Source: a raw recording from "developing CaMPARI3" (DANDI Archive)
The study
CaMPARI is a fluorescent calcium sensor that violet light converts permanently from green to red while calcium is high. Its fluorescence also dims reversibly on binding calcium, opposite in sign to GCaMP. To develop CaMPARI3, the authors expressed CaMPARI1 and candidate variants in mice with viral vectors and compared them by two-photon imaging of living visual cortex.

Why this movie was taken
It is one of many recordings for that comparison. Mouse phpV12-2 (60 days old, sex not recorded) carries CaMPARI1 variant 12, delivered by retro-orbital PHP.N-capsid virus. Imaging was at 950 nm, about 80 µm deep, during visual stimulation whose type and timing are not stored. Left: fluorescence; calcium rises darken it. Right: same area, dimming below each pixel's 85th percentile in the clip, in noise units, shown white. The clip has 150 frames, 0.4 s apart (0 to 59.6 s), each averaging 12 raw frames from the recording's end (7841-9640 of 9640). It is a 172x172 px crop, smoothed, enlarged 2-fold and placed using the authors' traces, so not a random sample. No scale; no motion or bleaching correction. Faint mottle is noise; movement, bleaching, stray light or vessel shadows can also show.

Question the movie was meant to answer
Does this variant's fluorescence change in the living cortex during visual stimulation, and if so where and when?

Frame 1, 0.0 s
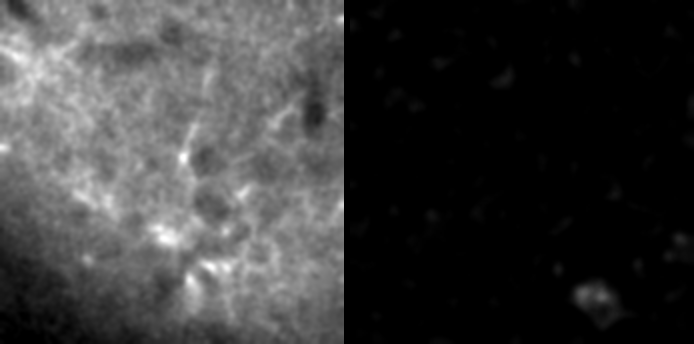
This is superficial mouse visual cortex, about 80 µm down, around the border of layers 1 and 2, where neuropil (fine dendrites, axons and synapses) surrounds scattered cell bodies. Spikes open voltage-gated calcium channels, and calcium also enters through synaptic receptors. Pumps and exchangers then clear it over fractions of a second to seconds. CaMPARI1 variant 12 binds that calcium through calmodulin and dims, so an active cell should darken and then recover. The experiment asks whether this reversible dimming is visible in living cortex during visual stimulation; permanent photoconversion is a separate readout.

The sensor already fills the neuropil and a few bright processes, probably dendrites. Rounded dark areas are probably weakly labelled somata or nuclei, while the darkest gaps and the shaded corner are more likely blood vessels or their shadows. Most tissue sits near its own bright, low-calcium reference. One patch of about soma size, beside the bright processes in the lower part of the field, is already moderately dimmed, with two stronger spots inside it. That fits a neuron with raised calcium when the clip opens, perhaps from activity begun earlier. A single frame cannot exclude movement or slow drift; recovery and repeated dimming confined to this patch would favour calcium.

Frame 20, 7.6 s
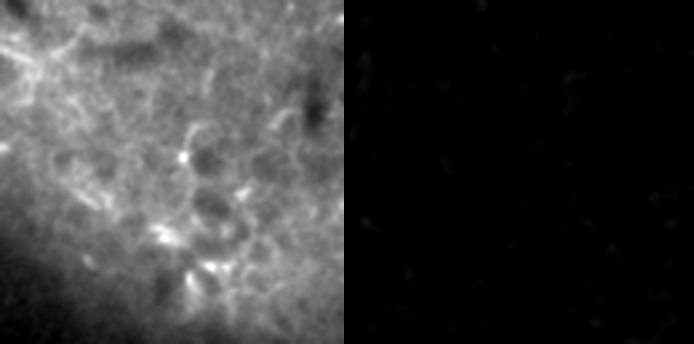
One neuron completes a calcium transient: its dimming strengthens from 0 to 1.2 s, is still strong at 2.4 s, has fallen to about a third of its peak by 4.0 s and is near baseline from 5.2 s. The opening patch was therefore the early part of a larger response, not just the tail of an older one. Further spikes probably let calcium in faster than pumps and exchangers could clear it; once firing slowed, calcium left variant 12 and the fluorescence recovered over about four seconds. CaMPARI1 unbinds calcium slowly (PMC6202339), so the sensor itself may set part of that pace.

At its strongest, the dimming forms a ring around a weaker centre, as expected if the sensor fills the cytoplasm and is largely kept out of the nucleus. It is strongest and lasts longest at one pole, where a faint streak leads away at 1.2 s, possibly the base of a dendrite.

Neighbouring somata and neuropil show no comparable dimming, and the bright processes hold position. This favours calcium over movement. Without stimulus times, visual drive cannot be assigned.

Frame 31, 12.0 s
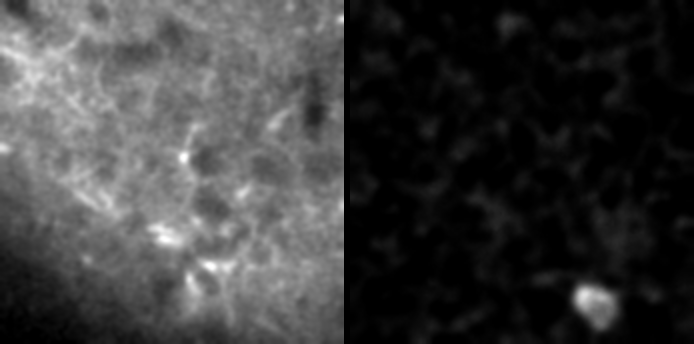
The same neuron raises its calcium twice more. Its soma is quiet at 7.6 s, strongly dimmed by 8.4 s and at its darkest near 8.8 s. It has recovered only about halfway by 10.4 s when it dims again, clearly by 11.2 s and more strongly at 12.0 s. Probably a burst of spikes opened calcium channels each time, and the second burst arrived before pumps, exchangers and sensor unbinding had cleared the first load. Dimming that repeats at one soma and starts to reverse within a second or two was the test set earlier, and it makes bleaching or drift a poor explanation.

The first rise is two-lobed and strongest at the pole that led before. The second is a ring at 11.2 s, then nearly fills the soma. The filling may be cytoplasm above and below the nucleus, or calcium reaching any nuclear sensor.

The whole neuropil also dims by about 2% with each rise, bottoming near 8.4 and 12.0 s. The tissue does not shift measurably, and the bright processes dim no more than the tissue between them. Shared synaptic calcium is therefore a good candidate, as neuropil responses in mouse V1 are coherent over at least 200 µm (PMC5519560), though a small focus or brightness change is not excluded. No second soma clearly responds.

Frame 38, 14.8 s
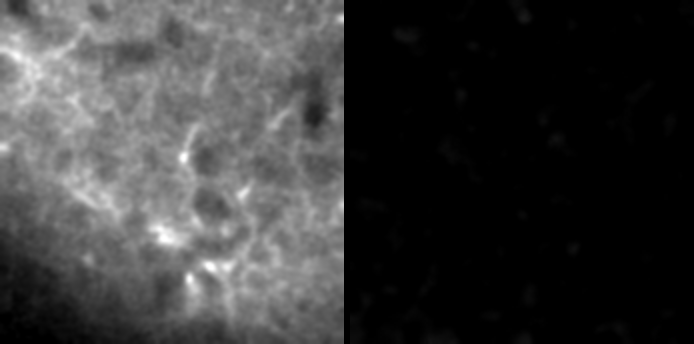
The neuron clears its third calcium load and returns to rest. Its soma is strongly dimmed at 12.0 s, clearly weaker by 12.8 s, a faint ring holding roughly a third of the peak at 13.6 s, and close to baseline by 14.4 s. Firing has probably slowed or stopped, letting pumps and exchangers remove calcium so that variant 12 releases it and brightens. This roughly two-second fall combines calcium clearance, sensor unbinding and any late spikes, so it is not a pure pump rate.

The centre recovers ahead of the rim, restoring the ring by 12.4 s, and the pole that led before keeps the strongest signal through 12.8 s. The cytoplasm, especially at that pole, therefore still carries most of the response.

The weak neuropil dimming reverses over the same two to three seconds, with no measurable shift of the tissue. Neuropil calcium falling together with the soma's would explain this, although a focus or brightness change settling back remains possible. No other soma clearly responds.

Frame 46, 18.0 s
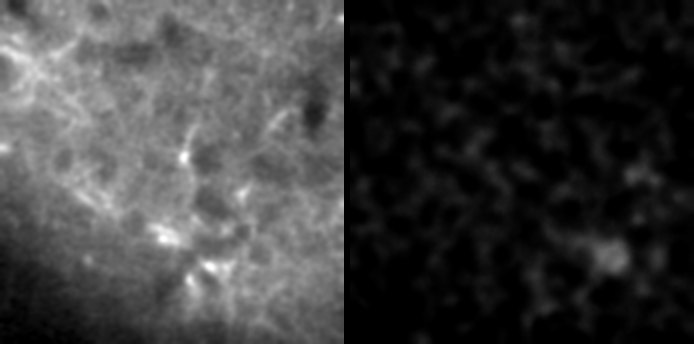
A second neuron, lying just above the first and little more than one soma diameter away, begins a calcium rise while the first stays at rest. The pair is quiet at 14.8 s. The new soma dims slightly at 16.0 s, clearly by 16.4 s and more at 16.8 s, then eases a little at 17.6 s and strengthens again at 18.0 s. It has stayed moderate for over 1.5 s, unlike the first neuron's steeper rises. Weaker, sustained or repeated firing probably keeps calcium entry close to the rate of clearance, though the small dip could be noise.

The signal is strongest along one side at 16.8 s and fills the soma more evenly by 18.0 s. A faint streak leads away toward the bright processes, possibly a calcium-loaded dendrite base, but it is barely stronger than its surroundings.

The neuropil dims across the whole field from 16.0 s, starting together with the soma and reaching about 2 to 3% by 18.0 s. The tissue holds position and dims in proportion to its brightness, so synaptic calcium driven along with the cell is plausible; a focus or brightness change is not excluded. The soma's dimming clearly exceeds it, so somatic calcium remains the best explanation there.

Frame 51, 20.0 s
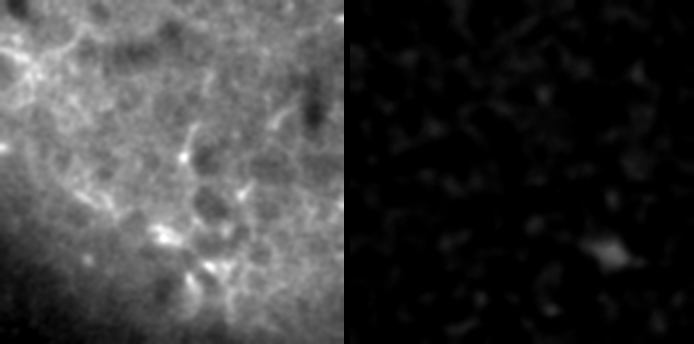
The upper neuron's calcium rise grows into a strong transient and then begins to clear. Its soma dims sharply from 18.0 to 18.8 s, weakens from 19.2 s, and still holds about 60% of its peak dimming at 20.0 s. The moderate phase seen earlier was therefore a lead-in rather than a settled plateau. Probably firing intensified, so calcium entry outran the pumps and exchangers, then slowed and let variant 12 release calcium. The lower neuron stays at rest throughout.

Dimming fills the soma with no clear ring, although at rest the sensor outlines this soma as a bright rim around a darker centre. Cytoplasm above or below the nucleus, some nuclear sensor, or the smoothing of the signal could fill in the middle. The streak on the side nearer the bright processes now stays joined to the soma from 18.4 to 20.0 s, strengthening the case for a calcium-loaded dendrite base. A fainter point opposite it at 19.6 and 20.0 s could be another process or noise.

The neuropil is dimmest at 18.4 s and much of that dimming has reversed by 20.0 s, while the soma remains strongly dimmed, so a field-wide change cannot explain the soma's response.

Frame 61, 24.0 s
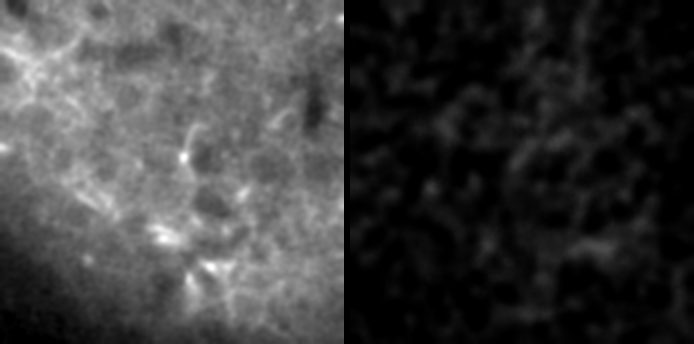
The upper neuron finishes clearing its calcium load. Its soma is still moderately dimmed at 20.0 s, only a faint remnant at 20.8 s and close to baseline by 21.2 s, and it stays quiet through 23.2 s. The streak fades along with the soma, which fits calcium leaving a dendrite base, although general noise there limits that reading. Firing has probably paused, so pumps and exchangers again outpace entry.

At 24.0 s a weak, elongated dimming returns at the soma's edge, on the side where the streak lay. The neuropil darkens across the field in the same frame, without a measurable shift of the tissue, but the soma darkens more than its surroundings. This could open this cell's second rise, and growth confined to the soma would favour calcium.

Farther toward the upper neuropil, a faint small patch stays put from 20.8 to 21.2 s, then gives way to diffuse mottle. Local synaptic or dendritic calcium is possible, but the signal is too weak to call a response.

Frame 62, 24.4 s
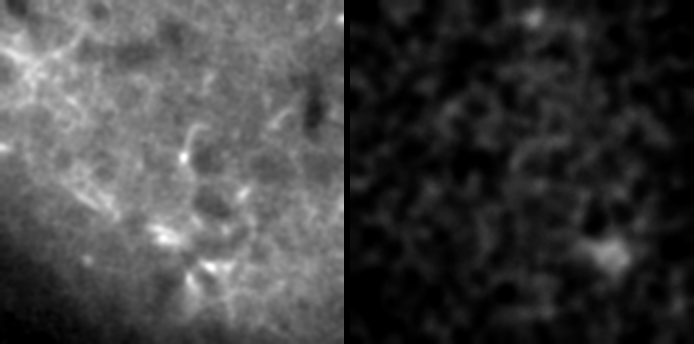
The upper neuron begins a second calcium rise. The weak dimming at the soma's edge at 24.0 s grows within 0.4 s into a compact patch that fills most of the soma. From 23.6 to 24.4 s the soma loses about 6% of its fluorescence while the surrounding tissue loses under 2%, so the extra fall in the cell favours calcium, and the 24.0 s edge signal was probably the start of this rise. Spiking has probably resumed after about three quiet seconds, letting calcium in through voltage-gated channels faster than it can be cleared.

The neuropil dimming itself nearly doubles in strength between 24.0 and 24.4 s and covers the whole field. Because it starts with the soma and leaves the tissue in place, widespread synaptic calcium is a reasonable candidate, though a focus or brightness change could add.

The dimming still tapers from the soma along the side nearer the bright processes, where the streak appeared during the cell's first rise. Its return at the same place supports a calcium-loaded dendrite base. No ring is visible.

Near the upper edge of the field, a small patch dims more than the tissue around it. It could be local calcium in a process or noise.

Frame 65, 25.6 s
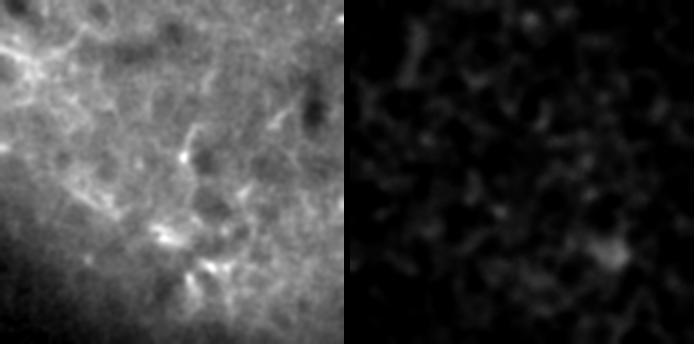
The upper neuron's second calcium rise peaks and starts to clear. Its soma dims further from 24.4 to 24.8 s, stays strong at 25.2 s and falls to roughly 70% of its peak by 25.6 s, measured against its surroundings. A short burst of spikes probably loaded the cytoplasm within about a second. Entry then slowed, so pumps and exchangers gained ground and variant 12 began releasing calcium and brightening.

The response fills the soma and still tapers toward the bright processes through 25.2 s, then the taper weakens with the soma. This again fits a calcium-loaded dendrite base. The neuropil is dimmest at 24.8 s too, then recovers faster than the soma and has lost about half its dimming by 25.6 s. The shared timing suggests common synaptic drive, while the soma's slower recovery shows a calcium load of its own.

The small patch near the upper edge is stronger than the mottle from 24.4 to 25.2 s and then fades, making local calcium in a process somewhat plausible. A faint streak appearing near the upper bright process by 25.6 s could equally be slight movement. No other soma clearly responds.

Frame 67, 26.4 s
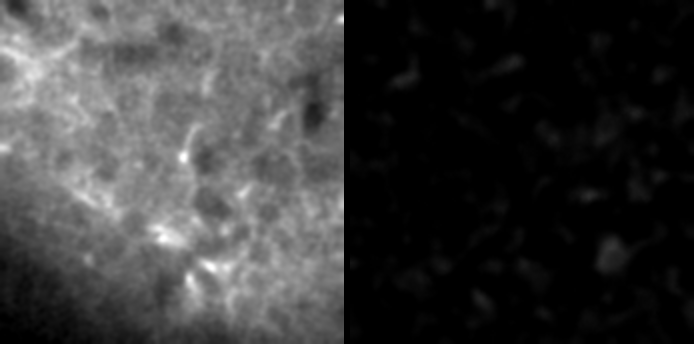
The upper neuron clears its calcium slowly. Its dimming looks much weaker from 25.6 to 26.4 s, but most of that apparent fall is the neuropil brightening around and over it. Measured against its surroundings, the soma still holds just over half its peak dimming at 26.4 s. Firing has probably slowed or stopped, so pumps and exchangers lower calcium and variant 12 brightens as it unbinds. Slow calcium unbinding, known for CaMPARI1 (PMC6202339), or a few late spikes could hold the remainder; this movie cannot separate them.

The neuropil returns to its bright state within about a second of its minimum, well ahead of the soma. Neuropil calcium may simply have been smaller and briefer, or part of the field-wide change may be brightness or focus.

The taper toward the bright processes is gone by 26.0 s, leaving a rounded, soma-sized remnant. A thin dendrite base could clear sooner than the soma because it has more membrane per volume, though a weak signal there would also be lost first. By 26.4 s the rim is marginally stronger than the centre, as expected for sensor in cytoplasm around a nucleus.

A faint spot in the neuropil near the cell persists throughout, too weak to call a response. No other soma clearly responds.

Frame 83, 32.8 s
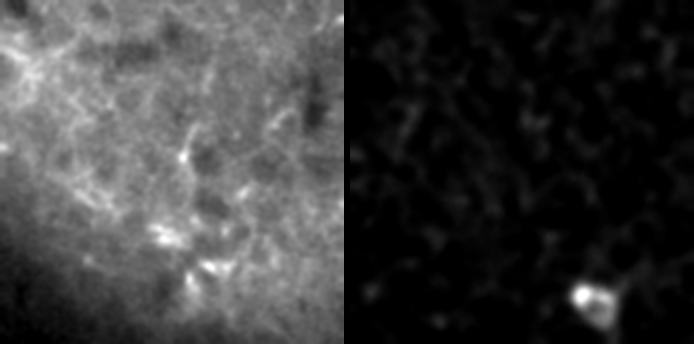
The lower neuron raises its calcium strongly again, its first response since 14 s. The upper neuron's remaining load fades slowly, to about a quarter of its peak by 27.6 s and close to nothing by 28.4 s. Both somata then look quiet until 31.6 s; the lower one begins to dim at 32.0 s and is sharply dimmed by 32.8 s. It probably fired a burst within that 1.2 s, letting calcium in faster than pumps could remove it.

The patches of the two cells do not overlap, and the bright processes hold position, so these are neighbouring cells rather than one that moved. Dimming forms a ring around a weaker centre, strongest at the same pole as in this cell's earlier transients, as expected for sensor in cytoplasm around a nucleus. Faint streaks leaving the opposite side may be dendrites.

The neuropil dims slightly twice, by about 1% near 29 s with neither soma responding, and again as the lower neuron rises. Shared input to the neuropil without enough drive to fire these two cells would explain the first, though a focus or brightness change is possible. Activity at different times suggests that the two somata are driven separately, but without stimulus times this remains unassigned.

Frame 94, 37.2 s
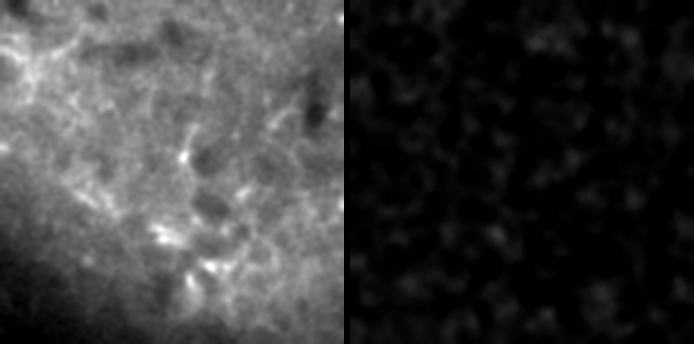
The lower neuron completes most of its calcium transient, with a slow tail. Dimming spreads and strengthens to 33.6 s, remains strong at 34.4 s, then drops below half its peak by 35.2 s. About a quarter still remains at 36.4 to 37.2 s, as a faint patch over the soma. Spiking probably continued past 32.8 s and then slowed or stopped. Pumps and exchangers could then outpace calcium entry, letting variant 12 unbind and brighten. The tail may be slow clearance of a large load, slow unbinding of the sensor or a few late spikes.

At the peak, two lobes flank a weaker centre, like this cell's two-lobed rise near 8.4 s. The ring shows again at 34.4 s, and the dominant pole is the strongest part still visible at 35.6 s. That pole may hold more cytoplasm and sensor in the focal plane, so its persistence need not mean slower clearance there.

The faint soma patch at 37.2 s is no stronger than mottle elsewhere, but it sits on the cell and continues the decline, so it fits the end of this response better than a new one. The upper neuron stays quiet throughout, so this transient was not shared by the pair.

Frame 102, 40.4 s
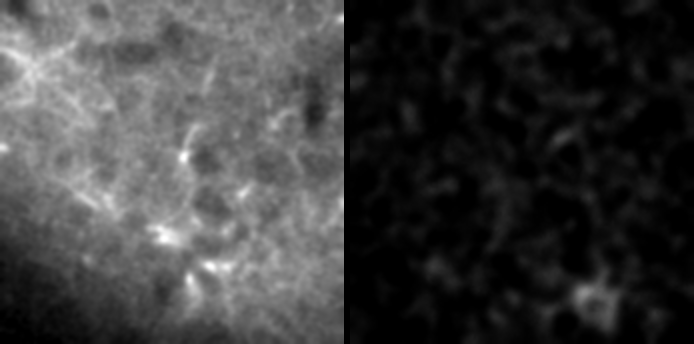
The lower neuron starts another calcium rise soon after clearing the last of the previous one. The faint patch over its soma at 37.2 s shrinks and is almost gone by 38.8 s, so the earlier load tailed off over about five seconds from its peak. A short dimmed streak then appears along the soma edge at 40.0 s, and by 40.4 s a clear ring surrounds a weaker centre. The cell has probably begun spiking again, so calcium is entering the cytoplasm faster than it can be cleared.

The ring is strongest at one pole, and a faint streak leaves the soma close by, possibly a dendrite base. This repeats the shape at 32.8 s and supports the same cell responding again. The neuropil dims slightly across the field from 40.0 s, starting with the soma and without measurable tissue movement. That fits shared synaptic input, though a brightness or focus change is possible; the soma's dimming is clearly stronger.

A small spot on a short bright process persists from 38.4 to 39.2 s, then weakens. It could be local calcium or slight movement of that process. No other soma shows comparable dimming.

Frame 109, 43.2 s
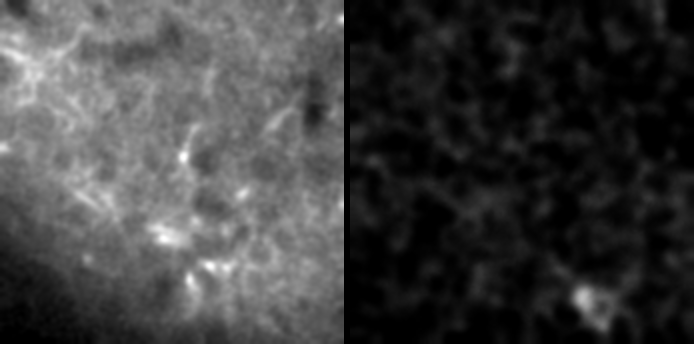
The lower neuron peaks, clears part of its calcium, then loads again well before reaching rest. Its soma dims further to a strong signal at 40.8 to 41.6 s and eases to a fainter ring at 42.4 and 42.8 s, which still carries more than half of that peak. It strengthens again by 43.2 s. Spiking probably slowed enough for pumps and exchangers to gain ground, then resumed while variant 12 was still partly calcium-bound. Closely spaced bursts like these can add to calcium left from the one before.

The rebound is concentrated at the pole that has led throughout, while the centre stays weak, as expected for cytoplasmic sensor around a nucleus. The neuropil dims with the first peak, brightens by 42.0 s, and dims again by 43.2 s, so it follows the soma's two rises at a much smaller size. Shared synaptic drive would produce this; a brightness change could add a little.

The streak above the soma fades after 40.8 s, and another appears beside the leading pole at 42.8 and 43.2 s. Either could be a dendrite base, though both are near noise level. The upper neuron shows no clear response.

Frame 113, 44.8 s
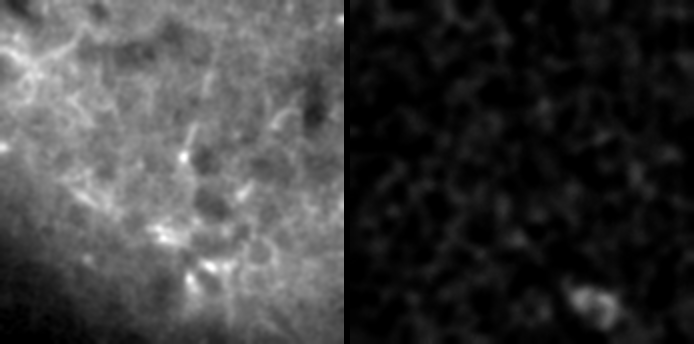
The lower neuron's second calcium load peaks and starts to clear. Its soma dims further to a maximum at 43.6 s, stays strong at 44.0 s, then weakens through 44.4 s to a moderate ring at 44.8 s. The renewed burst probably ended near the peak, after which pumps and exchangers outpaced entry and variant 12 began to unbind and brighten.

The leading pole gains most and then loses most, so by 44.8 s it is nearly matched by the opposite rim around a still weak centre. Calcium may be evening out through the cytoplasm, but a bright process elsewhere changes shape at 44.8 s, so a slight focus shift could also alter the balance.

The streak beside the leading pole persists, joins the soma by 44.0 s and fades with it, strengthening the case for a dendrite base. The neuropil also reaches its minimum at 43.6 s, only about 1.6% below its level at 42.0 s, and then brightens while the ring remains. The upper neuron stays quiet, so any input shared through the neuropil drives a strong somatic response in only one of the pair.

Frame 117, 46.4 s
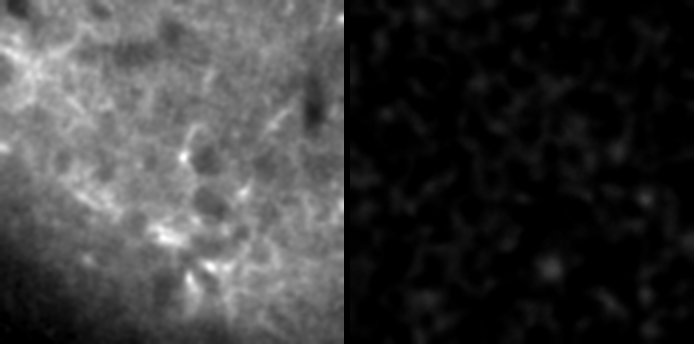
The lower neuron clears nearly all of its calcium and approaches rest. Its soma is still moderately dimmed at 45.2 s, weak by 45.6 s, and only a thin edge streak remains at 46.4 s. Firing has probably stopped, since no rebound interrupts this decline as it did at 43.2 s.

The rim nearer the bright processes fades first, leaving the far side as the last part visible. The near balance at 44.8 s was therefore brief and gives little support for calcium evening out. The far side may simply hold more cytoplasm and sensor in focus.

A compact spot, smaller than the active soma, appears beside the bright processes at 46.0 s and strengthens slightly by 46.4 s. It could be calcium in a dendrite, but other bright processes change shape over the same interval, and a slight movement or focus shift could dim the edge of a bright structure. Further growth or a spread along a process would favour calcium.

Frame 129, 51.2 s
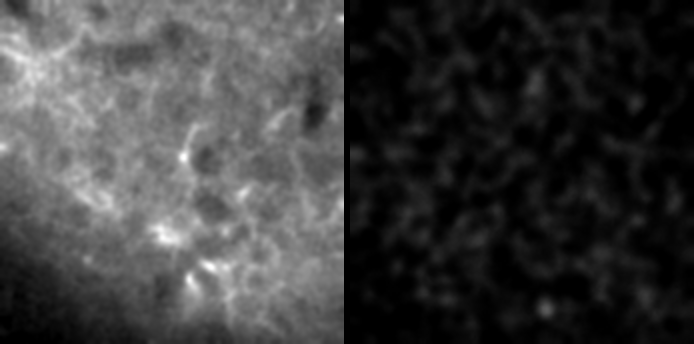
Both neurons stay at rest for nearly five seconds. The lower cell's last edge streak is gone by 47.2 s, and neither soma dims again through 51.2 s. Spiking is probably absent or too sparse to load the cytoplasm detectably, so variant 12 stays mostly calcium-free and bright. The long pause after two closely spaced responses fits activity that comes in episodes, though whether the stimulus sets them remains unknown.

The compact spot beside the bright processes disappears by 47.2 s without spreading, so the growth that would have favoured calcium did not follow.

By 51.2 s a new small spot dims beyond the lower end of a bright process, away from the active somata. A faint streak leads toward this place at 49.6 and 50.4 s, so calcium in a dendrite is possible. However, mottle rises across the whole neuropil at 51.2 s and the vessel-like shadow changes shape, so a slight focus shift or movement explains it at least as well.

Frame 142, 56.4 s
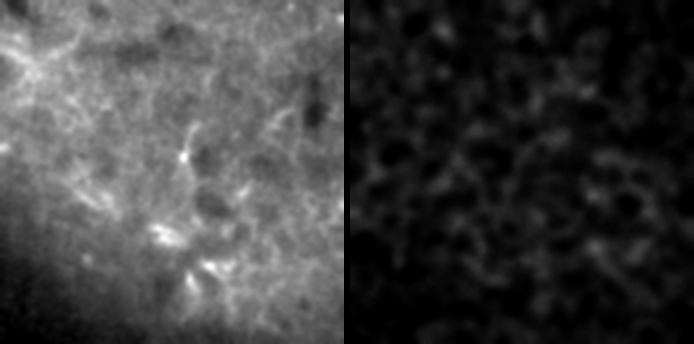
Neither neuron produces a strong calcium transient for another five seconds, but the upper one shows faint signs of activity. A compact spot dims at that soma's edge at 52.0 and 52.4 s, when the neuropil is also slightly dimmer, and the soma as a whole falls to roughly a quarter of its earlier peak response before recovering by 54.4 s. A few spikes or modest synaptic input could do this, though the signal barely exceeds the mottle. By 56.4 s the soma is slightly dimmed again, with a weak spot and streak at its edge, as the whole neuropil darkens. The lower neuron stays at rest, with pumps and exchangers holding calcium low and variant 12 mostly unbound and bright.

The small spot seen at 51.2 s fades by about 52.0 s without spreading along a process, which weakens the case for dendritic calcium. Other faint neuropil spots also fail to grow into a clear response.

Even in the quieter moment at 55.6 s the neuropil stays further below its reference than in the first quiet periods. Its fluorescence has slipped by about 2% since the first seconds. Slow bleaching, drift or a raised calcium baseline could each cause that, but the loss is small beside the soma responses.

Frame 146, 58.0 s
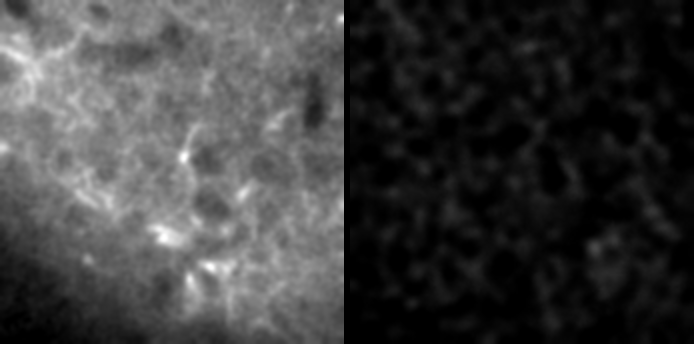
The upper neuron probably holds slightly raised calcium while the surrounding neuropil returns toward its bright, low-calcium reference. A compact spot at one edge of its soma strengthens from 56.4 to 56.8 s and stays put to 58.0 s, and from 57.2 s a broken, weak ring is visible beside it. The spot lies close to where this cell's rises at 16.8 and 24.0 s first showed, which favours the same neuron, and the lower cell stays at rest. The neuropil is dimmest at 56.8 s and then brightens by 58.0 s, while the soma changes little relative to its surroundings. A field-wide change does not readily explain why this patch remains, although local movement could.

If it is calcium, a few spikes or modest synaptic input probably caused it, with clearance nearly matching entry. The resemblance to the weak lead-in at 16.8 s fits drive that is just enough to load the cytoplasm slightly. No strong somatic transient develops, and without stimulus times visual drive remains unassigned.

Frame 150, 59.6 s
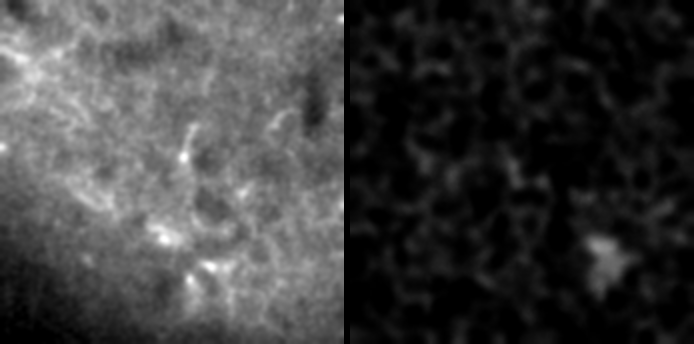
The upper neuron develops a strong calcium rise, so the weak signal at 58.0 s was probably its lead-in. Dimming changes little to 58.4 s, grows sharply by 58.8 s and more slowly to a maximum at 59.6 s, when it reaches roughly 60% of this cell's largest response. Sparse spikes probably gave way to a burst, with calcium entry outrunning pumps and exchangers. A weak lead-in followed by a steeper rise repeats the sequence of 16.4 to 18.8 s in the same cell.

The pole that led as a compact spot remains strongest, while the weak centre fills in. Short extensions from the patch, one of them toward the lower neuron, may be dendrite bases. The patch covers the soma that was active at 18.8 and 24.8 s, and the lower neuron itself shows no clear response. The neuropil changes little over the same second, far less than the patch.

The clip ends before recovery, so reversibility is untested here, though earlier transients recovered within seconds. Overall, variant 12 reports repeated, local somatic calcium rises. Whether vision drove them cannot be judged without stimulus times.

